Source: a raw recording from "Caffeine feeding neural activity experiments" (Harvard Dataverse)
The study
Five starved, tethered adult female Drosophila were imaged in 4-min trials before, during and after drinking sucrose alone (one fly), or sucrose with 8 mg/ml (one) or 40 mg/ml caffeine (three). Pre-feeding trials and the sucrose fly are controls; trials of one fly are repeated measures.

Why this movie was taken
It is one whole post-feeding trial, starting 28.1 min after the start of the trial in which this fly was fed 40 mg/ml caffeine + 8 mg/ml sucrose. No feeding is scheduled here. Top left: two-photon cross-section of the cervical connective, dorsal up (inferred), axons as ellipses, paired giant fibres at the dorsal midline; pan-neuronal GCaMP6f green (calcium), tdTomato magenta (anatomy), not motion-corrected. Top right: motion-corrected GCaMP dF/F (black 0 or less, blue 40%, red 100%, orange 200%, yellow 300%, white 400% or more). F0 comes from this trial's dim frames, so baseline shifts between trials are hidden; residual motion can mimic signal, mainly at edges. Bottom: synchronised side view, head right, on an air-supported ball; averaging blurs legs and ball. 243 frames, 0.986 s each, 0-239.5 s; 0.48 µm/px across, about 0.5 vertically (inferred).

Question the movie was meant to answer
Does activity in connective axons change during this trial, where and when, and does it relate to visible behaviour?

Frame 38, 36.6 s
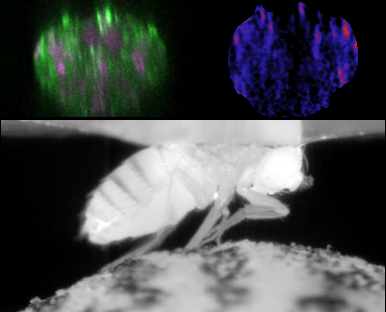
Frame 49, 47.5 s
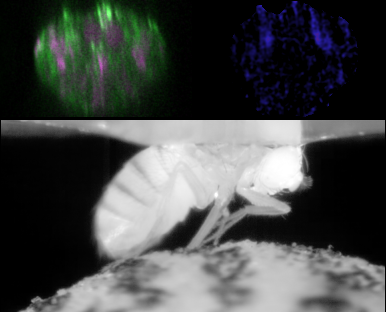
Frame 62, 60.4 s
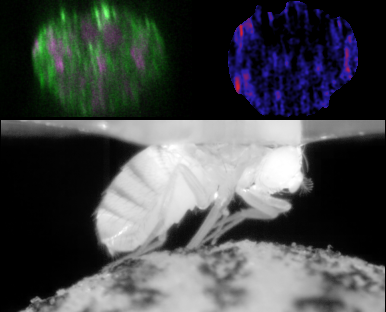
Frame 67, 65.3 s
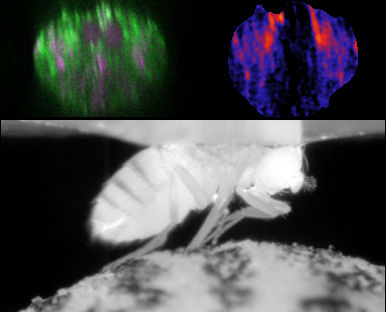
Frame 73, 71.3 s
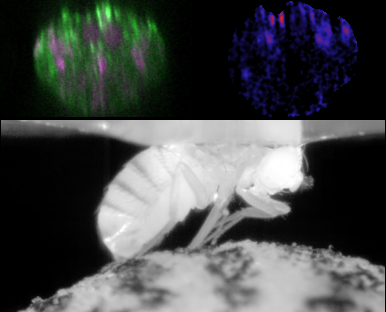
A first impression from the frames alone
A small bilateral dorsal axon group fires brief synchronous bursts independently of the bands, often near a change in abdominal direction. Seen: the same two sites burst together, often to about 150-240%, at 34.6, 42.6, 67-70, 113, 167, 191, 195-196, 212-218 and 238.5 s, and weakly at 52.5 s. They fire with the bands strong (68 s), rising (43 and 113 s) or nearly silent (196 and 212 s), and before both lifting and lowering. Raw GCaMP rises far more than tdTomato. Inference: they follow their own input and may mark a switch in abdominal motor state, contact of the abdominal tip, or a visceral event such as gut or reproductive-tract contraction. The link with reversals is by eye and untested, and frequent abdominal movement makes chance coincidence likely.

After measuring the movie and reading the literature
Two neck axon spots flash together
In one fly filmed after drinking caffeine, a small spot of nerve fibres on each side of the neck lit up together ten times in four minutes, a real calcium signal that did not line up with changes in abdominal direction and whose cause and identity are unknown.

Two limits first. The tests that would give this signal a cause could not be run: there were no pre-feeding trials of this fly, no other high-caffeine fly and no cell-type label. The proposed behavioural link was run and came out against the reader.

What is seen, in one trial of one fly, is that a small dorsal lateral spot on each side of the neck connective brightens in brief bursts. I detected ten, and in all ten raw GCaMP rises clearly on both sides. The two spots correlate at 0.96, and 0.94 after removing band and global activity; shifted traces reach only 0.29. Bursts rise within one or two seconds and fade over a few. At onset, the slow dorsal bands stand at their chance level (p=0.88).

Could processing have made this? Each movie frame averages 16 scans, so synchrony means within about a second, and brief movements are blurred. F0 comes from dim frames, which sets the percentages but not the raw rise. Some motion is present: the image is over 1 px from its median position at seven of ten events, and tdTomato rises at all ten. But the green rise is larger at every event, the red-to-green slope matches that of the bands, and the three events within 1 px look the same. I judge artefact unlikely as the whole cause.

The link to abdominal reversals is not supported: bursts are no nearer to reversals than chance (p=0.83), and six of ten fall near a large movement when six are expected. Tip contact is also at chance (4 of 10 against 3.7). A slight rise in abdominal motion after onset (p=0.02-0.04) does not survive correction, though ten events cannot exclude a weak link. Visceral events are invisible here.

Recurrence is partial. The 14-min low-caffeine trial has a similar pair, with 10 of 18 events confirmed on both sides in raw data. The 10-min trial of that fly shows it in dF/F, but only 1 of 13 events passes. The sucrose fly shows it in 0 of 2 trials, with the right site at the mask edge. A proboscis link suggested by stills was not borne out by brightness (p=0.63 and 0.07), although one head-region map reached p=0.027.

That these are axons of a matched pair with a shared input is inference. Their identity, direction and any caffeine effect are untested. The source text describes whole-connective waves, not this. The nearest paper I opened, PMC9605690, already separates matched axon pairs by position and activity. What is left as new is this pair's sparse synchronous timing: a new case of a known kind.

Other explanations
1) Switch of abdominal direction: about 8%. Onset to nearest reversal 4.9 frames v 4.0 by chance (p=0.83); 3-4 of 10 within 2 frames of a silhouette reversal v 3.8-6.6 expected; 6 of 10 within 3 frames of a big movement v 6.0. The same method finds band links (abdominal length r=-0.47, signed movement r=0.26, each p<0.005 uncorrected). For it: abdominal motion 1-3 s after onset is slightly raised (energy p=0.021, angle change p=0.038), not surviving 65 tests.
2) Abdominal tip contact: about 3%. 4 of 10 bursts within 2 frames of contact onset v 3.7 expected (p=0.50); in contact at 3 of 10 onsets v 3.0 (p=0.61) (brightness proxy).
3) Visceral event: about 10%, not testable in this view.
4) Proboscis or mouthparts: about 5%. Stills in the low-caffeine fly suggested it, but proboscis-gap brightness gives r=-0.02 (p=0.63) and r=0.15 (p=0.07). Head-window map: p=0.60 here, 0.11, and 0.027 in low-caffeine 10 min. Mouth motion 8 s before bursts here: r=0.19, nominal p<0.005, one of 9 features, unexplained.
5) Motion, focus or edge artefact as the whole cause: about 4%; green rises far more than red at 10 of 10 events.
6) Caffeine effect: cannot tell; no pre-feeding control, and the sucrose fly lacks the pair.

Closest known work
Nearest, opened in passages: PMC9605690 (Aymanns et al. 2022). Same: connective cross-section, axon pairs recognised by position and activity; methyl salicylate (MSC)-encoding axons dorsal and lateral to the giant fibres. Differs: descending axons only, linked to odour or grooming. Left as new: only the sparse synchronous timing of this dorsal lateral pair with no resolved behaviour.
PMC10076225 (Chen et al. 2023; opened in passages): ascending axon pairs encoding rest, puffs, proboscis extension; PE neurons ramp over trains. Differs: sparse lines, ramping; abdominal-ganglion neurons excluded.
PMC9411199 (source; opened in passages): whole-connective waves, as above.
PMC12222017 (connectome) and PMC10356611 (oviDN calcium): not opened, search abstracts only; leads, not tests.

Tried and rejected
Abdominal angle, silhouette PCA, reversals at three prominences, lift-only, lower-only, big moves: chance. Tip contact: chance. Leg, foreleg, antenna, ball: chance. Abdominal length lag -3: r=-0.25, p=0.089. Proboscis: see rivals. Burst timing relative to band level, rise or fall: chance. A more lateral pair in all 4 other movies (r|global 0.77-0.92) follows global activity (0.71-0.83), so not taken as the homologue. Low-caffeine 10 min raw check weak: trace-to-raw r 0.41-0.67, focus link r=0.24. My first draft overcounted this as a full repeat and called four bursts shift-free; a check corrects both.

